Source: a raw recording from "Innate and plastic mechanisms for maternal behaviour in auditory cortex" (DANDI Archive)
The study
The authors image calcium in excitatory or inhibitory neurons of the auditory cortex of female mice while playing pure tones, recorded pup distress calls, or calls morphed in tempo. They compare pup-naive virgins with pup-experienced females to ask how much of the cortex's sensitivity to pup calls is innate, and how experience and oxytocin shape it.

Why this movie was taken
It is one of many recordings in the collection, made to measure neuronal responses to sounds; it was not chosen for what it shows and may be uneventful. Mouse EV84 (C57BL/6) is a virgin female co-housed with a mother and litter. Her right auditory cortex is imaged in vivo by two-photon microscopy of a calcium indicator (type not recorded) in excitatory neurons; a cell brightens as calcium rises with firing. Pure tones in half-octave steps were played, but their times are not stored, so no change can be tied to a tone. One grey panel; 232 frames, about 0.256 s apart, 0 to 59.14 s, from raw frames 244-477 of 1450. Running mean of 3 frames (0.8 s), light smoothing, fixed contrast, gamma 0.7, enlarged 1.5-fold. No motion or bleaching correction; orientation, depth and scale are not given.

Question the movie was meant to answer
Do excitatory neurons in an experienced female's auditory cortex change in calcium while pure tones are played, and which ones?

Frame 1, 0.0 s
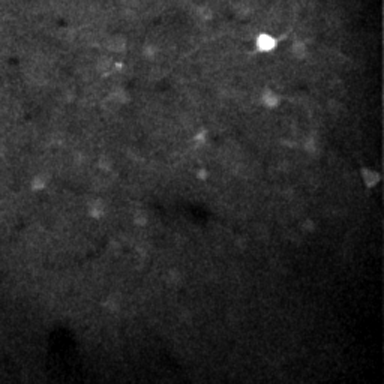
Excitatory neurons of the right auditory cortex, in a virgin female living with a mother and litter, sit here in a felt of dendrites and axons that also carries the calcium indicator. When such a neuron fires, voltage-gated channels let calcium into the soma; the indicator binds it and brightens within a fraction of a second, then dims over about a second or more as pumps clear the calcium. In auditory cortex generally, each cell fires best to certain frequencies, often sparsely and unreliably, so pure tones should recruit only subsets of neurons, on top of spontaneous firing. The recording asks which cells do so here.

At this moment most of the population appears to be at low calcium: a dozen or so somata stand only slightly above the diffuse neuropil, and others probably lie unseen at rest. One neuron is far brighter, its soma saturated and its proximal dendrites visible. It may be firing strongly, but heavy indicator expression or chronically high calcium in an unhealthy cell would look the same in one frame, and saturation could hide further rises. A triangular soma at the edge of the field has a pyramidal cell's outline. The dark patches are probably blood vessels or their shadows, which contain no indicator.

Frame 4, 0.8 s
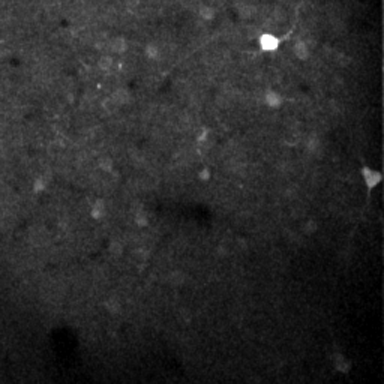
The edge triangular neuron has probably just fired. Its soma doubles in contrast within 0.8 s and a fine process lights up below it, as expected if spikes open calcium channels in soma and dendrite together; decay is still to come. A soma in the far corner, hardly distinguishable at first, brightens over the same interval, so the two may share an input or merely coincide. The brightest neuron stays saturated, but a curved dendrite and a long thin process running from it brighten too, so it is probably active and not merely heavily labelled.

Other cells do the opposite. The soma below the brightest neuron and a cell beside a small vessel both dim, as if pumps were clearing calcium from earlier firing. Cells changing in opposite directions, while resting somata and vessels keep their appearance, favour calcium over a change of depth. The tissue does slip sideways, but by less than a tenth of a soma width. A few resting somata look like faint rings, as expected when the indicator fills the cytoplasm but is excluded from the nucleus, a pattern usual in healthy cells.

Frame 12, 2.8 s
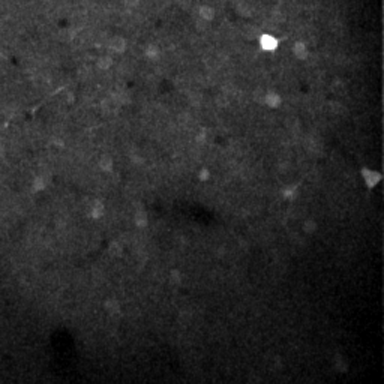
The edge triangular neuron is now probably clearing its calcium, while a second, smaller neuron fires. The triangular soma peaks near 1.0 s and loses about a quarter of its contrast by 2.6 s; its lower process is gone sooner, as expected of a thin branch with much membrane for its volume. The far-corner soma, the cell beside the small vessel and the soma below the brightest neuron dim too, and the brightest neuron's dendrites fade while its soma stays saturated.

The small neuron, barely visible at 2.0 s, stands out with fine dendrites by 2.6 to 2.8 s. Spikes invading the dendrites would raise calcium in the whole cell this quickly, and its decay is still to come.

Thin neurites and puncta elsewhere light up one after another: puncta and a short neurite near 1.3 to 1.8 s, then a longer one beside a dark vessel-like spot. Resting somata and vessel cross-sections keep their contrast throughout, so these are probably axons or dendrites active at different moments. A very small depth change could still add to the finest of them.

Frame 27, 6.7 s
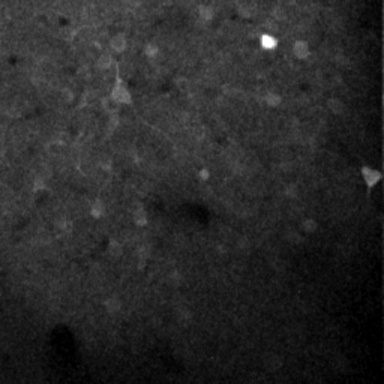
A pyramidal neuron is probably firing. Between 6.1 and 6.7 s its soma, thick apical dendrite and a thin oblique process emerge from neuropil where no such cell was distinguishable. Action potentials spreading back into the dendrites would open calcium channels there as well as in the soma, lighting the whole cell at once. Resting somata and vessels do not change, which argues against a change of depth. The edge triangular neuron, which had lost nearly half its contrast since 1.0 s, rises again at 6.4 to 6.7 s and its lower process returns, so it is probably firing a second time; the two cells may share an input.

The small neuron with fine dendrites completes a transient: it peaks at 2.8 s, falls to half in about 1.5 s and is almost gone by 5.4 s. A fast rise and slower fall is what calcium entry and pumping produce. The soma below the brightest neuron has also sunk close to neuropil level. The brightest neuron's saturated area begins to shrink after about 4 s, so it is probably starting to clear calcium too.

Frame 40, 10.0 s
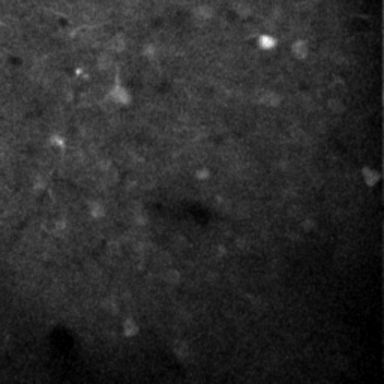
The pyramidal neuron is probably clearing calcium, but not down to rest, while a small neuron to its lower left fires. The pyramidal soma peaks at about 7.3 s, loses roughly a third of its contrast by 8.7 s, and then holds, with a slight rise near 10.0 s. Further spikes would sustain somatic calcium in this way, while the thin oblique process, fading by 9.0 s, empties faster.

The small left-hand neuron is barely visible at 8.2 s, bright by 9.0 s and a third dimmer by 9.5 s: an abrupt rise and partial fall, as a short burst would give. Its bright cap sits on one side of the cell, and a sideways process lights with it.

The edge triangular neuron peaks again at 7.2 s and falls to half in about 2.6 s, and its process is gone earlier. A previously unseen soma far below brightens from 9.5 to 10.0 s. The brightest neuron's saturated area keeps shrinking smoothly. Resting somata and vessels hold their contrast, so these separate time courses are probably calcium in individual cells, not a new depth.

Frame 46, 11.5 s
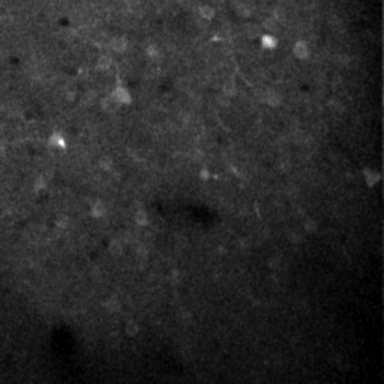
The small left-hand neuron is probably firing again. Its soma keeps dimming until about 11.0 s, then more than doubles in contrast by 11.5 s while neighbouring somata hold steady, as a burst of spikes opening calcium channels would do. The brightest spot fills the same side of the cell as in its first response and the same sideways process lights up, so this is a fixed part of its anatomy and not a new section.

The recently revealed far soma completes a short transient: it peaks near 10.2 s, falls to half in under a second and is only a dim ring by 11.5 s, its nucleus dark again as calcium is cleared.

A branched neurite emerges from 10.2 s, is strongest near 11.0 s, then fades, while puncta elsewhere brighten at other moments. With vessels and resting somata unchanged, these are probably active dendrites or axons. The pyramidal soma stays part-way up beside a dim ring-like neighbour, as if firing slowly. The brightest neuron has now come out of saturation, so its calcium has been falling for several seconds.

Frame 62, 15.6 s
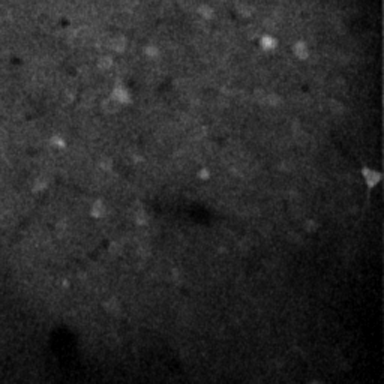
The small left-hand neuron and the pyramidal neuron have probably both fired and are now clearing calcium. The left-hand soma peaks at 12.0 s and the pyramidal soma about half a second later, with its apical dendrite and thin oblique process lit again. Each then falls to half in about two seconds, while nearby resting somata hold steady. A rapid rise followed by a slower decay fits spikes and then pumping. Their near-coincidence could reflect shared input, though two events do not establish it.

The left-hand neuron's sideways process fades sooner than its soma, as expected of a thin branch. A bright spot on its flank near 14.3 s comes and goes; it may be local calcium in a crossing neurite.

The edge triangular neuron, which had been dimming since 7.2 s, triples in contrast between 14.6 and 15.6 s and regains its lower process, so it has probably fired for a third time. The brightest neuron continues a smooth decline that began at about 4 s; it keeps its outline, which favours slow calcium clearance over defocus.

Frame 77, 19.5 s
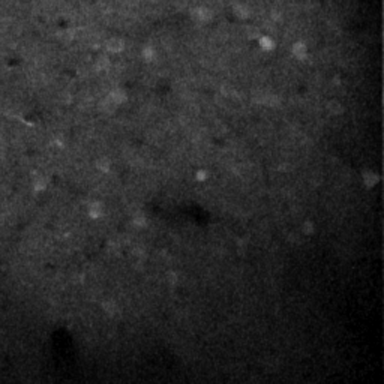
Most of the neurons that fired earlier are now returning to low calcium, and no soma shows a new large transient. The edge triangular neuron falls to half in about 2.6 s from its peak at 15.6 s, its lower process disappearing first. The pyramidal neuron and the small left-hand neuron fade smoothly towards neuropil level, and the ring-like neighbour of the pyramidal cell becomes easier to see as that glow declines. The brightest neuron also keeps falling. Pumps removing calcium faster than sparse spikes admit it would give this shared decline, and resting somata do not share it.

Neurites remain active. At 18.2 s a winding neurite brightens above a left-hand soma, with a short bright segment nearby, while that soma barely changes; the segment then fades over about a second. A different neurite lights up near a vessel from 19.2 s. These are probably axons or dendrites of cells whose somata lie elsewhere. At 19.5 s the tissue slips sideways by about a tenth of a soma width, probably through a small body movement, which is too little to explain these changes.

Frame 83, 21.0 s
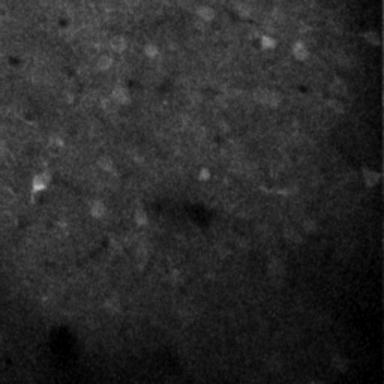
A second left-hand neuron has probably just fired. It lies about three soma widths from the one followed since 8.2 s, which stays near rest. The soma barely changes until 20.5 s and then rises almost threefold in contrast by 21.0 s, while the somata around it hold steady. A burst of spikes could admit calcium this abruptly. A short piece of process below it is already lit from 20.0 s, and joins the soma as it brightens; dendritic input may have preceded the somatic spikes, or the first spot may belong to another neurite. The brightest part is the lower side of the cell, beneath a fainter neighbour. Decay is still to come.

Other processes act on their own schedules: the neurite beside the vessel, lit since 19.2 s, peaks near 20.2 s and fades, while a curved neurite and a faint soma at the far edge emerge by 21.0 s. Vessels and resting somata are unchanged apart from recovery from the slight sideways slip, so activity in separate cells explains this better than a shift in depth.

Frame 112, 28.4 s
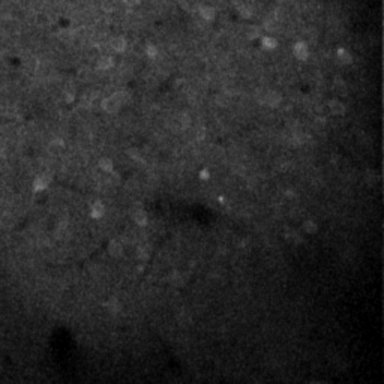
The second left-hand neuron completes a clear calcium transient. Its soma peaks at 21.5 s, falls to half in about 1.8 s and reaches a plateau above rest by 24.6 s; its downward process empties faster, as expected where membrane is plentiful for the volume. A smaller rise near 27.1 s suggests a few more spikes. A neighbour of the brightest neuron also brightens briefly at 22.0 to 22.5 s.

A far-edge cell flashes twice, near 21.8 and 27.9 s, each time with its brightest spot on the same flank. The repeat suggests a fixed structure, perhaps a dendrite's base or a second cell, firing on two occasions.

The neurite at the left edge that lit near 20.2 s lights again in the same place at 25.6 s, and a punctum beside the large vessel that flashed at 5.1 s flashes again by 28.4 s. Such repeats from stable positions are easier to explain by recurring activity in one axon or dendrite than by drift. The edge triangular neuron sinks slowly to background by 28 s and the brightest neuron approaches rest.

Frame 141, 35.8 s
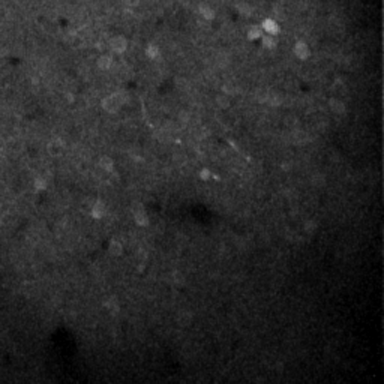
Two adjacent neurons fire in sequence, giving two of the strongest calcium transients so far. The first, barely distinguishable from neuropil at 29.7 s, is near saturation by 31.0 to 31.5 s, with proximal dendrites lit on either side of the soma. Spikes invading the dendrites would open calcium channels throughout the cell. Its left-hand neighbour, which had a small transient at 22.5 s, follows about a second later and peaks at 32.5 s. Both then dim in place as well-defined somata, to half in about 2.8 and 1.8 s, which fits pumps removing calcium.

The soma touching them from below is the formerly brightest neuron, now near rest; it hardly changes, and nor does the pale soma to the side. Touching cells can thus be active at different times. Shared input or coincidence could explain the pairing, and nothing here ties it to a tone.

The far-edge cell flashes a third time near 30.3 s and then fades. A long neurite crosses the left half near 31.0 s, and others light by 35.8 s, one where a punctum was lit at 11.5 s; these are probably active processes.

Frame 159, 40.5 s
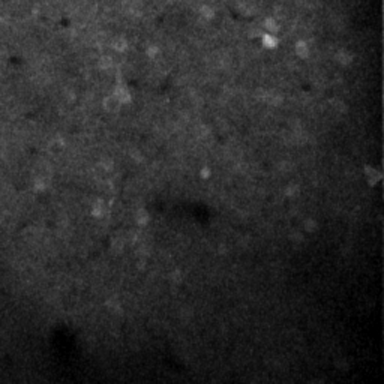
The neuron touching the earlier pair from below, the brightest cell at the start, has probably begun to fire again. Its soma stays near rest until 39.7 s, then roughly triples in contrast by 40.5 s, while the pale cell to its side holds steady and the pair above does not brighten. Spikes opening calcium channels would explain so abrupt a rise in one cell; its decay is still to come.

The pair keeps dimming, nearly to rest by 40 s. Their tails last longer than the initial fall, so a few further spikes may have slowed them.

The pyramidal neuron fires again. It rises in steps from about 38 s and peaks at 39.4 s with the same apical dendrite and oblique process that lit at 6.7 to 7.4 s, then falls to half in about a second. The return of the same arbor with the soma supports spiking rather than a chance section. The small neuron with fine dendrites has a third transient at 37.1 to 37.6 s, and the edge triangular neuron two small ones near 38.9 and 40.4 s. The neurites lit at 35.8 s have mostly faded by 36.6 s.

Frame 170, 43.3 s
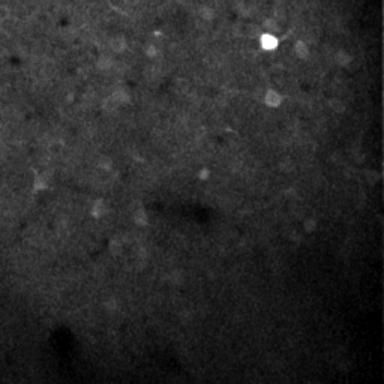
The neuron below the earlier pair is firing hard. Its soma enters saturation from 41.0 s, is mostly saturated by 41.5 s and stays so through 43.3 s, which hides any decay, while the pale cell to its side holds steady and the nearest cell above keeps dimming. Much of its arbor lights up with it: a curved dendrite, several branches descending from the soma and a long process to the left, including the curved dendrite and leftward process seen in the first second. Spikes spreading through the dendrites would do this. By 43.3 s little more than the dendrite's base remains, because thin branches clear calcium faster than the soma.

A neuron farther below, hardly above neuropil at 42.8 s, becomes a bright ring with fine processes by 43.3 s, and the second left-hand neuron brightens with processes extending upward and sideways. Both have probably begun to fire. The pyramidal and edge triangular neurons meanwhile keep declining from their last transients. Resting somata and vessels hold their contrast through all this, although the tissue slips by under a tenth of a soma width near 41 s.

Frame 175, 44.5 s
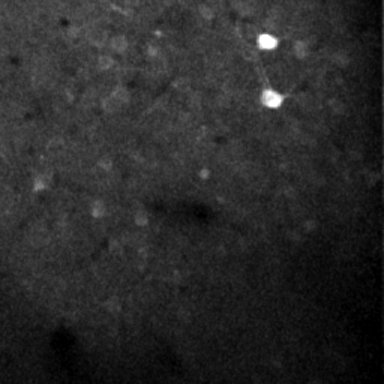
The neuron farther below, already a sharp ring at 43.3 s, has very probably fired, and this is among the clearest responses so far. Its soma climbs steadily to a peak near saturation at 44.5 s while keeping its place and outline, and the somata around it change little. The climb outlasts the 0.8 s averaging, so repeated spikes probably added calcium faster than pumps removed it. Its nucleus, dark at first, becomes hard to see as the soma brightens; saturation and out-of-focus cytoplasm could hide it, or calcium may reach indicator in the nucleus. Thin processes extending upward and to the side light from 43.8 s, as expected if spikes invade dendrites. The same cell was dimming during the first eight seconds, so this is probably a second bout of firing.

The brightest neuron remains saturated, but its dendrites have faded, suggesting that its firing has already slackened. The second left-hand neuron holds near a modest peak reached at about 44 s and its upward process fades, so it probably fired only briefly. A faint diagonal neurite also appears, probably active on its own.

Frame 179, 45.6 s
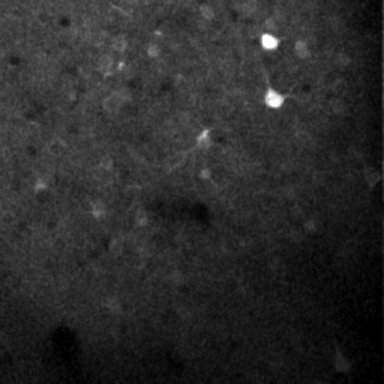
A neuron beside the small vessel has probably fired. It is near rest until 45.1 s; by 45.3 s a soma with a bright upper process stands out, and by 45.6 s it is several times stronger, with a long oblique neurite and fainter ones fanning downward. Spikes invading the dendrites would light the arbor this way, while the small soma just below does not brighten. The same cell was visible and fading during the first seconds of the recording, so it has been active before.

Two others join it within about half a second: the edge triangular neuron and the triangular soma in the far corner, which also brightened together in the first second. Their joint return suggests an input shared by some of these cells, perhaps a sound or a change of arousal, but two occasions cannot settle that.

The neuron that climbed by 44.5 s is just past its peak and keeps an upper process, so clearance is only beginning. A bright spot among the left-hand somata by 45.3 s is probably local calcium in a neurite, because vessels and resting somata show no change of depth.

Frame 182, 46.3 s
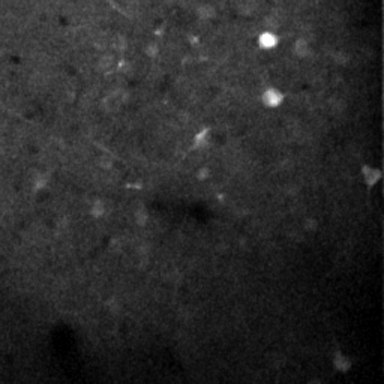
The neuron beside the small vessel is probably already clearing calcium, as is the one that climbed by 44.5 s, while the edge triangular neuron and the far-corner soma reach their peaks. The vessel-side neuron peaks at 45.8 s; by 46.3 s its fanning neurites have gone, the oblique one is fading and the soma has dimmed. The climbing neuron loses its upper dendrite first, and its soma drops below saturation by 46.3 s. Thin branches have more membrane for their volume and so empty sooner than a soma, which is the order seen in both cells.

The edge triangular neuron has risen about fourfold since 45.1 s, again with its lower process, and the far-corner soma shows an upward process. A diagonal neurite and several puncta light up near 46.3 s too. This is the densest activity since the start, and may follow a sound or a small body movement: the tissue slips by about a tenth of a soma width now, but after these cells had begun to rise, and resting somata keep nearly all their contrast.

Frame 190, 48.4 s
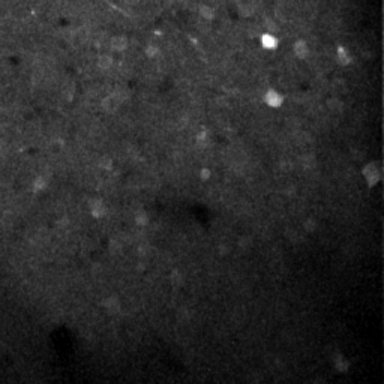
The neuron that climbed by 44.5 s is clearing its calcium, which completes a convincing transient. Its soma dims steadily while keeping its place and a sharp outline, and has fallen to about half of its peak signal by 48 s. The neuron beside the small vessel, the edge triangular neuron and the far-corner soma are decaying too, each at its own rate, as cells with different spike counts, buffering and pumping would.

A neuron at the far side of the pale soma has probably just fired. It is faint at 47.6 s and distinct by 48.1 s, with a bright spot on its upper flank, while the pale soma holds steady. The spot sits where it did at 21.8, 27.9 and 30.3 s, so this is a recurrent event in one structure.

Between 47.9 and 48.4 s the edge triangular neuron's outline broadens abruptly on one side. A second soma touching it has probably lit up, although its own shape could be changing with a slight movement. A branched neurite peaks at 47.1 s and fades over the next second or two.

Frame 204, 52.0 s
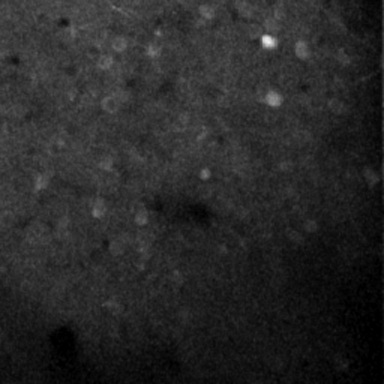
The neuron beyond the pale soma completes a calcium transient. Its soma and upper bright spot peak at about 48.7 s, fall to half in about 1.3 s and fade to a faint outline by 52.0 s, while the pale soma stays sharp. Pumping after a short burst would give this time course.

The neuron that climbed by 44.5 s keeps dimming as a compact soma, now to about a third of its peak contrast. Its tail is slower than most others here, so occasional further spikes or strong buffering by the indicator may be stretching it. The brightest cell is slower still: its saturated area has been shrinking since about 44 s and is gone by 52.0 s. The edge triangular neuron, its neighbour and the far-corner soma also sink towards rest, and the neuron beside the small vessel shows a small second rise near 49.9 s.

A left-hand neurite lights at three points in a row at 49.4 to 50.7 s and vanishes. The same three points lit together at about 3.3 s, so this is probably one axon or dendrite active twice. Resting ring-like somata do not brighten.

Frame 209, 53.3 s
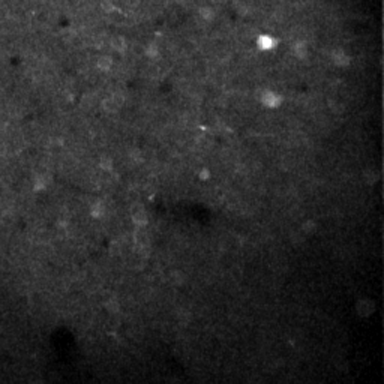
The brightest cell is firing again, together with several others. Its soma, which had fallen out of saturation, rises steeply from about 52.7 s and is partly saturated again by 53.3 s. The neuron that climbed by 44.5 s reverses its decline and brightens modestly, and a soma beyond the pale one appears just below the place of the earlier bright spot, probably a second cell there. A ring-like soma near the far edge has been rising since 52.2 s, as has a punctum with thin neurites beside the small vessel. Spikes admitting calcium in each would explain these rises, and a shared input or a change of arousal could explain their timing.

The pale soma softens and dims slightly at 53.0 to 53.3 s and other resting cells lose a little contrast, so the animal has probably moved and the focus has shifted briefly. That blurs cells and cannot by itself produce the brightest cell's steep rise, but it may distort the smaller changes. The edge triangular neuron goes on fading from its earlier transient.

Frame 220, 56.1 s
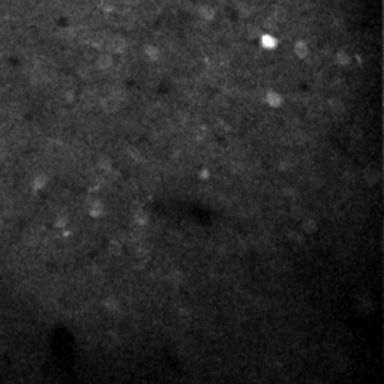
The cells that brightened at about 53 s are now clearing calcium. The brightest cell peaks at 54.0 s and has lost part of its saturated area by 56.1 s. The neuron that climbed by 44.5 s is compact again and returns to the level it had before its small rise. The soma beyond the pale one peaks near 54.3 s and falls to half in about 1.3 s, and the ring-like far-edge soma peaks at about the same time and falls more slowly. A common onset followed by separate decays fits one shared event and then pumping in each cell.

The pale soma is sharp again by 54 to 55.6 s, so the focus shift at 53 s was brief, and the transients outlast it.

Left of the brightest cell, a process with a bright punctum and a long, thin neurite light together at 54.3 s, and the thin neurite is gone first; both are probably active dendrites or axons. A fine process beside the soma beyond the pale one peaks near 55.6 s, and a bright spot beside a left-hand soma is visible by 56.1 s, probably local calcium in a neurite.

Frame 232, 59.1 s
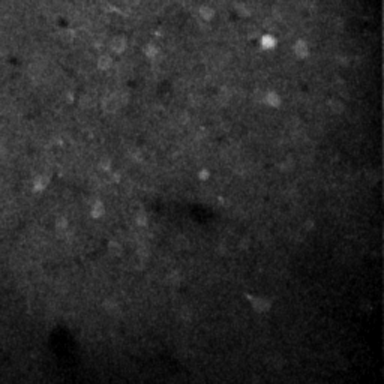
The brightest cell is clearing calcium steadily. Its saturated area shrinks from 54 s and is gone by about 58.5 s, and its contrast has fallen by nearly 40 per cent from the 54.0 s peak, while the pale soma beside it is unchanged. This is slower than in any other cell here. The soma beyond the pale one and the neuron that climbed by 44.5 s also sink towards rest.

A neuron with a pyramidal outline probably fires at the very end. It emerges from dark neuropil at 58.4 s, and its soma and tapering dendrite are still brightening at 59.1 s; a faint rise at the same place near 8.7 s suggests that it had fired before. Its decay falls outside the recording. The bright spot beside the left-hand soma has gone while that soma persists, so it was probably brief calcium in a neurite.

Overall, about fifteen somata and many neurites have shown abrupt rises and slower decays in a nearly steady field, so a sparse subset of excitatory neurons was active. Without tone times none can be called tone-responsive.

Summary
Excitatory neurons admit calcium when they spike and then pump it out. About fifteen somata show this here: each brightens within about a second and usually falls to half in one to three and a half seconds, often with its dendrites lit at the start. Vessels and resting ring-like somata keep their place to within about a tenth of a soma width and their contrast to within about 7%, so the field is nearly steady; a slight focus loss at 53 s is the main exception. Very small depth changes may still affect the finest neurites.

The brightest cell is saturated at first, sinks to rest by about 30 s, fires again at 40–41.5 s and once more at 53–54 s. The pyramidal neuron (7.3, 12.5, 39.4 s) and the edge triangular neuron (1.0, 7.2, 15.6, 46.3 s) light the same processes at repeated events. Two different left-hand neurons respond, one at 9.0 and 12.0 s, the other at 21.5 s. An adjacent pair fires at 31.5 and 32.5 s, and the neuron below the brightest cell at 44.5 s.

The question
Partly answered. Excitatory neurons do change calcium during the tone session, in a sparse subset at different times, while many resting cells do not change. The best supported are the adjacent pair, the neuron that peaked at 44.5 s, the brightest cell, the two left-hand neurons, the pyramidal neuron, the edge triangular neuron and the cell beside the small vessel (45.8 s). Tone-evoked and spontaneous firing cannot be separated without tone times, and one animal cannot show an effect of experience.

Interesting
1. Some of the same cells are active together twice. The edge triangular and far-corner neurons rise in the first second, when the vessel-side neuron, the brightest cell and the one below it are already bright; all five rise again between 40 and 46 s. A sound, shared input or arousal could recruit them. Low to moderate confidence, from two occasions. Test: tone times, many repeats and video of the body.

2. The brightest cell takes roughly eight to ten seconds to fall to half, though saturation inflates this. High indicator concentration could slow it by buffering: in other cortex, transients decayed more slowly with viral than with transgenic GCaMP6s, and stronger buffering was suggested as a cause (PMC4177405). Continued firing would look similar. Moderate confidence. Test: cell-attached recording with measured expression.

3. Three touching neurons fire at different times: one at 31.5 s, its neighbour a second later, and the brightest cell below only at 40–41.5 s. In mouse auditory cortex nearby neurons can prefer different frequencies (PMC7269667), which could explain this; local inhibition or chance could too. Low confidence. Test: map each cell's tuning, then block inhibition.

